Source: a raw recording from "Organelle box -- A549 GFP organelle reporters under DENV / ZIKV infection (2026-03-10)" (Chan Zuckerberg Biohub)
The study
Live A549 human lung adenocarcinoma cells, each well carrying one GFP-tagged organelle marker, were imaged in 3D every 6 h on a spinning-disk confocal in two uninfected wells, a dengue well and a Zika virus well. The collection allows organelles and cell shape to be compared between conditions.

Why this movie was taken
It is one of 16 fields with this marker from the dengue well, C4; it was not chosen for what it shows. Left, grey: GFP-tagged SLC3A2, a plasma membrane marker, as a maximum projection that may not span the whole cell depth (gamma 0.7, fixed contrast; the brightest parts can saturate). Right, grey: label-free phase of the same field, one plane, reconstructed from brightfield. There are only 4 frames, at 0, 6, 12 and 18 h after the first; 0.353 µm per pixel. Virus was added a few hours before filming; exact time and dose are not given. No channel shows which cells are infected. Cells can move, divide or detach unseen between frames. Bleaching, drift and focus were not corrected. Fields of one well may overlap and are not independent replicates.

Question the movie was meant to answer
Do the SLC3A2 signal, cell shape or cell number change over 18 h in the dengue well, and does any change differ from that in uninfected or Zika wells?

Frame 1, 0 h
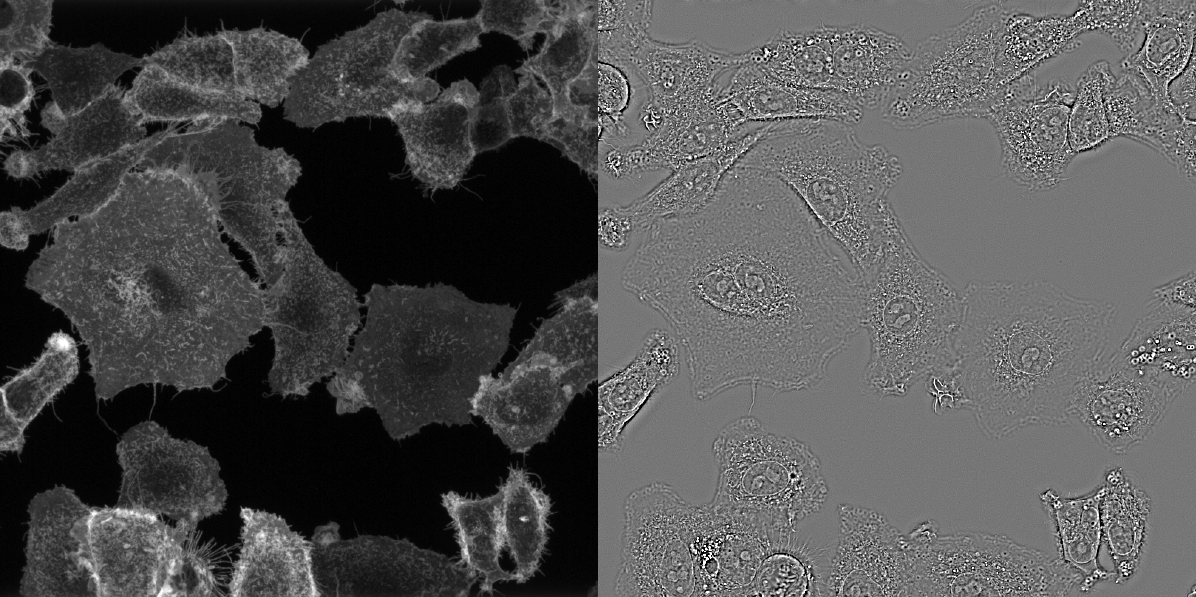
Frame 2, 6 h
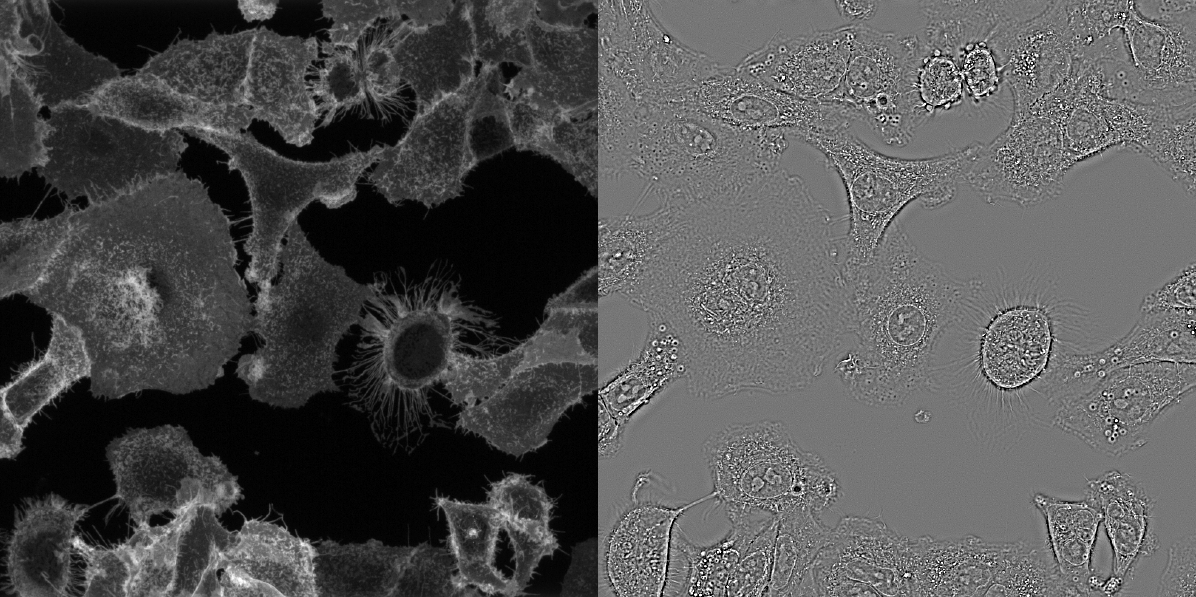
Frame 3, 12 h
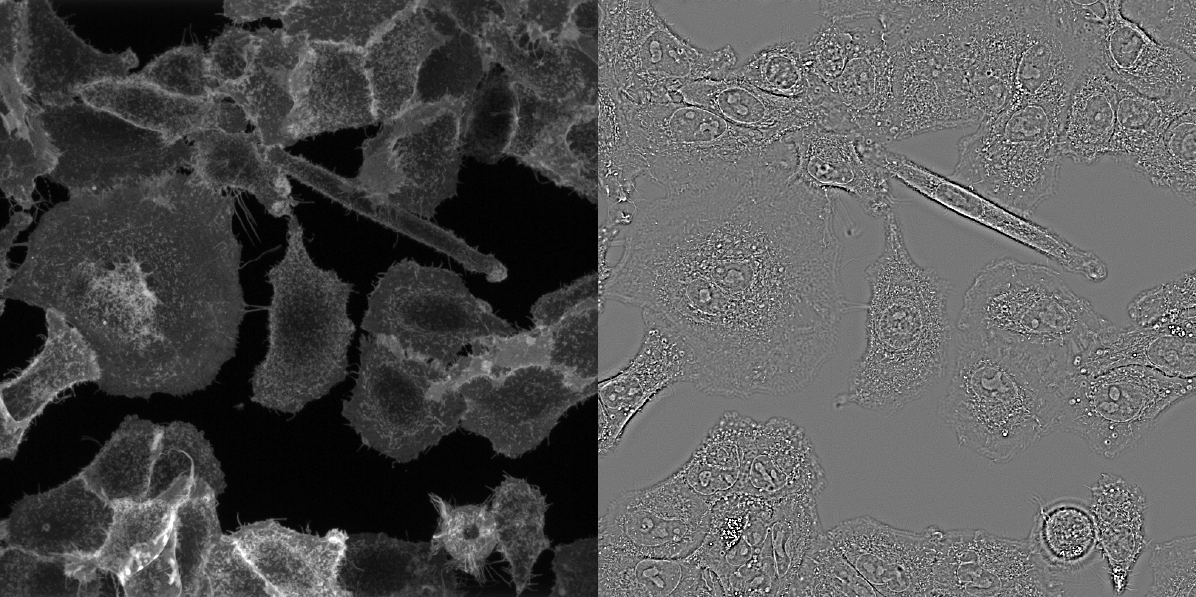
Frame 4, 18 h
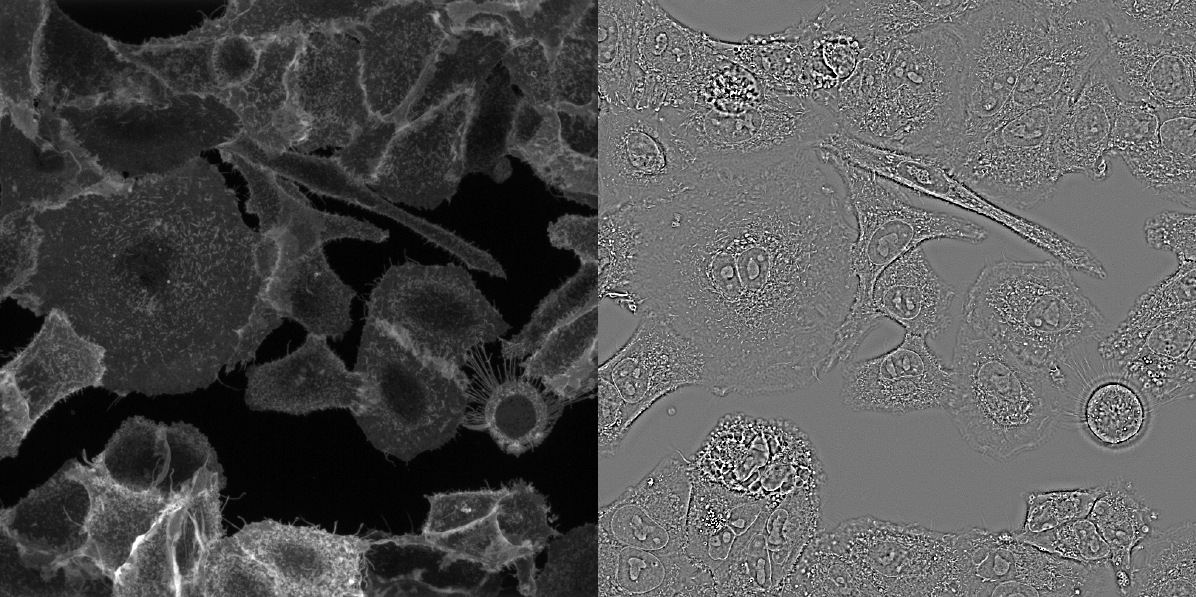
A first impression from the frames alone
Both probable sister cells become vacuolated in the same interval while adjoining cells do not. The frames show one nucleated cell here at 6 h, two nuclei separated by an SLC3A2-bright seam at 12 h, and a coarse honeycomb of vesicles around both nuclei at 18 h. The cells touching them below lack a comparable honeycomb. The pair beyond the giant cell's neighbour also probably divided before 12 h and shows no such honeycomb, so recent division alone does not explain it. Inference: the trigger may have been inherited from the mother, for example infection before division, a shared endolysosomal defect or incomplete cytoplasmic separation. A local effect on neighbouring cells is the alternative. Dengue is known to remodel ER, but the label-free image cannot identify these vesicles.

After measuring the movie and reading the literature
Probable sister cells fill with vacuoles together
In a dengue-treated well, two probable sister cells filled with large vacuoles in the same 6-hour gap, as did both members of 3 of the 4 candidate sister pairs seen in three dengue fields, but whether kinship or infection is the cause was not tested.

Three tests the claim needs cannot be run here: infection staining, lineage tracking at short intervals, and a marker for the vacuoles. What follows is therefore about appearance.

The observation holds. One mononucleate cell at 6 h gives way to two nuclei with an SLC3A2 seam at 12 h, and by 18 h dark, bright-rimmed compartments surround both nuclei. Texture in the pair rises from 5.8 to 12.7 while three control regions hardly change. None of three touching cells shows a honeycomb. Phase is one plane, so projection cannot have made the vacuoles, although out-of-plane vacuoles in neighbours could be missed.

The change is not peculiar to this pair. Large vacuoles are seen by 18 h in all four infected fields: 2, 5, 2 and about 4 cells. They are seen in neither of two uninfected fields. One cell had them at 12 h and none at 6 h. With one well per virus, well and virus are confounded. Virus-associated vacuolation is the likeliest cause but was not tested. Vacuoles derived from ER are known for Zika virus (PMC6971992), and dengue vacuolates blood phagocytes (PMC8121593).

Kinship is less certain. In the dengue fields, four candidate sister pairs have a vacuolated member and in three both members do. The best has a bridge at 12 h, and both halves rise at 18 h (6.6 to 11.0 and 7.9 to 12.1). Only 1 of 9 cells touching the three concordant pairs is vacuolated, but the pairs were noticed because they matched, so this contrast is biased. Without the DENV_5 lower doublet, whose compartments are smaller, concordance is 2 of 3.

Several findings count against a special sister effect. The DENV_5 neighbour, separate since 0 h, changes with the bridged pair (3.7 to 12.2), although it may be an older relative. A DENV_8 doublet is discordant by eye, though the texture measure does not see this. Three contiguous Zika cells are vacuolated, one not adjacent at 6 h. Because nearly all vacuolation becomes visible in the last gap, sharing that gap says little about a shared clock. An automatic detector was not specific.

An infected mother dividing would explain the pair simply. What remains possibly new is closer timing in sisters than in touching non-sisters; searches found no close match, and these data cannot decide it. Frames every 10-20 min, blind scoring of sisters and contacts, and infection, ER and lysosome markers in infected and uninfected wells would.

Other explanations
1. Local exposure or spread between touching cells, no lineage effect: 0.35. For: DENV_5 left neighbour; three contiguous cells in ZIKV_6, at least one not adjacent at 6 h, kinship unresolved. Against: 8 of 9 touching cells stay clear around the concordant dengue pairs. 
2. The two are not sisters (one migrated in): 0.15. Against: shared footprint, 12 h layout. For: 6 h gap, crowded cluster. 
3. One binucleate or incompletely divided cell: 0.1. Against: seam at 12 and 18 h; a projection cannot prove full separation. 
4. Vacuolation unrelated to infection: 0.15. Against: 0 of 2 uninfected fields. For: well and virus are confounded, few controls, and uninfected cells can hold compact granules. 
5. Imaging artefact: below 0.03 (a check controls; the phase panel is a single plane, not a projection, average or excerpt of time). A one-plane view could miss vacuoles in neighbours above or below focus, so 'neighbours lack them' is less secure than 'the pair has them'.

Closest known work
Nearest opened: PMC6971992 (review): ER-derived cytoplasmic vacuoles and paraptosis-like death in Zika-infected cells, citing Monel et al. 2017. Same: massive vacuoles with a flavivirus. Differs: Zika, and no sister comparison in the passages read. 
PMC7508361 (opened): Zika in human myoblasts, strong vacuolation by electron microscopy at 48 h. 
PMC8121593 (opened): dengue in whole blood, 82.5% vacuolated cells against 24.1% in mock at 24 h, tied to TNF-alpha; phagocytes, not epithelium. 
PMC13211393 (opened): no match for vacuolation. 
PMC5470047 (Monel et al. 2017): could not be opened, so its dengue and division content is unchecked. 
PMC5765116: abstract only. 
Left as possibly new: pairing of vacuolation in probable sisters; searches 20, 25 and 31 found no close match.

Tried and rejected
Measurements that went against the reading or failed: whole-field texture does not separate wells cleanly. The dark-compartment detector gave 14, 27, 21, 19 at 18 h in DENV_13, DENV_5, DENV_8, ZIKV_6 and 6, 5 in uninfected fields, but also 22 in DENV_8 at 12 h and 16 in the main field at 6 h, without visible honeycombs, so it is not specific. Texture does not detect the DENV_8 discordance: vacuolated cell 13.6 to 12.4, clear partner 12.3 to 11.1 from 12 to 18 h; that case rests on the eye. My first box for the DENV_5 upper pair was misplaced (7.2 to 6.2) and was corrected in a check. DENV_5 lower doublet has smaller compartments than the others, so its inclusion is a judgement; without it concordance is 2 of 3. Its and DENV_8's kinship is unproven because both were already doublets at 0 h. No significance test: too few pairs.

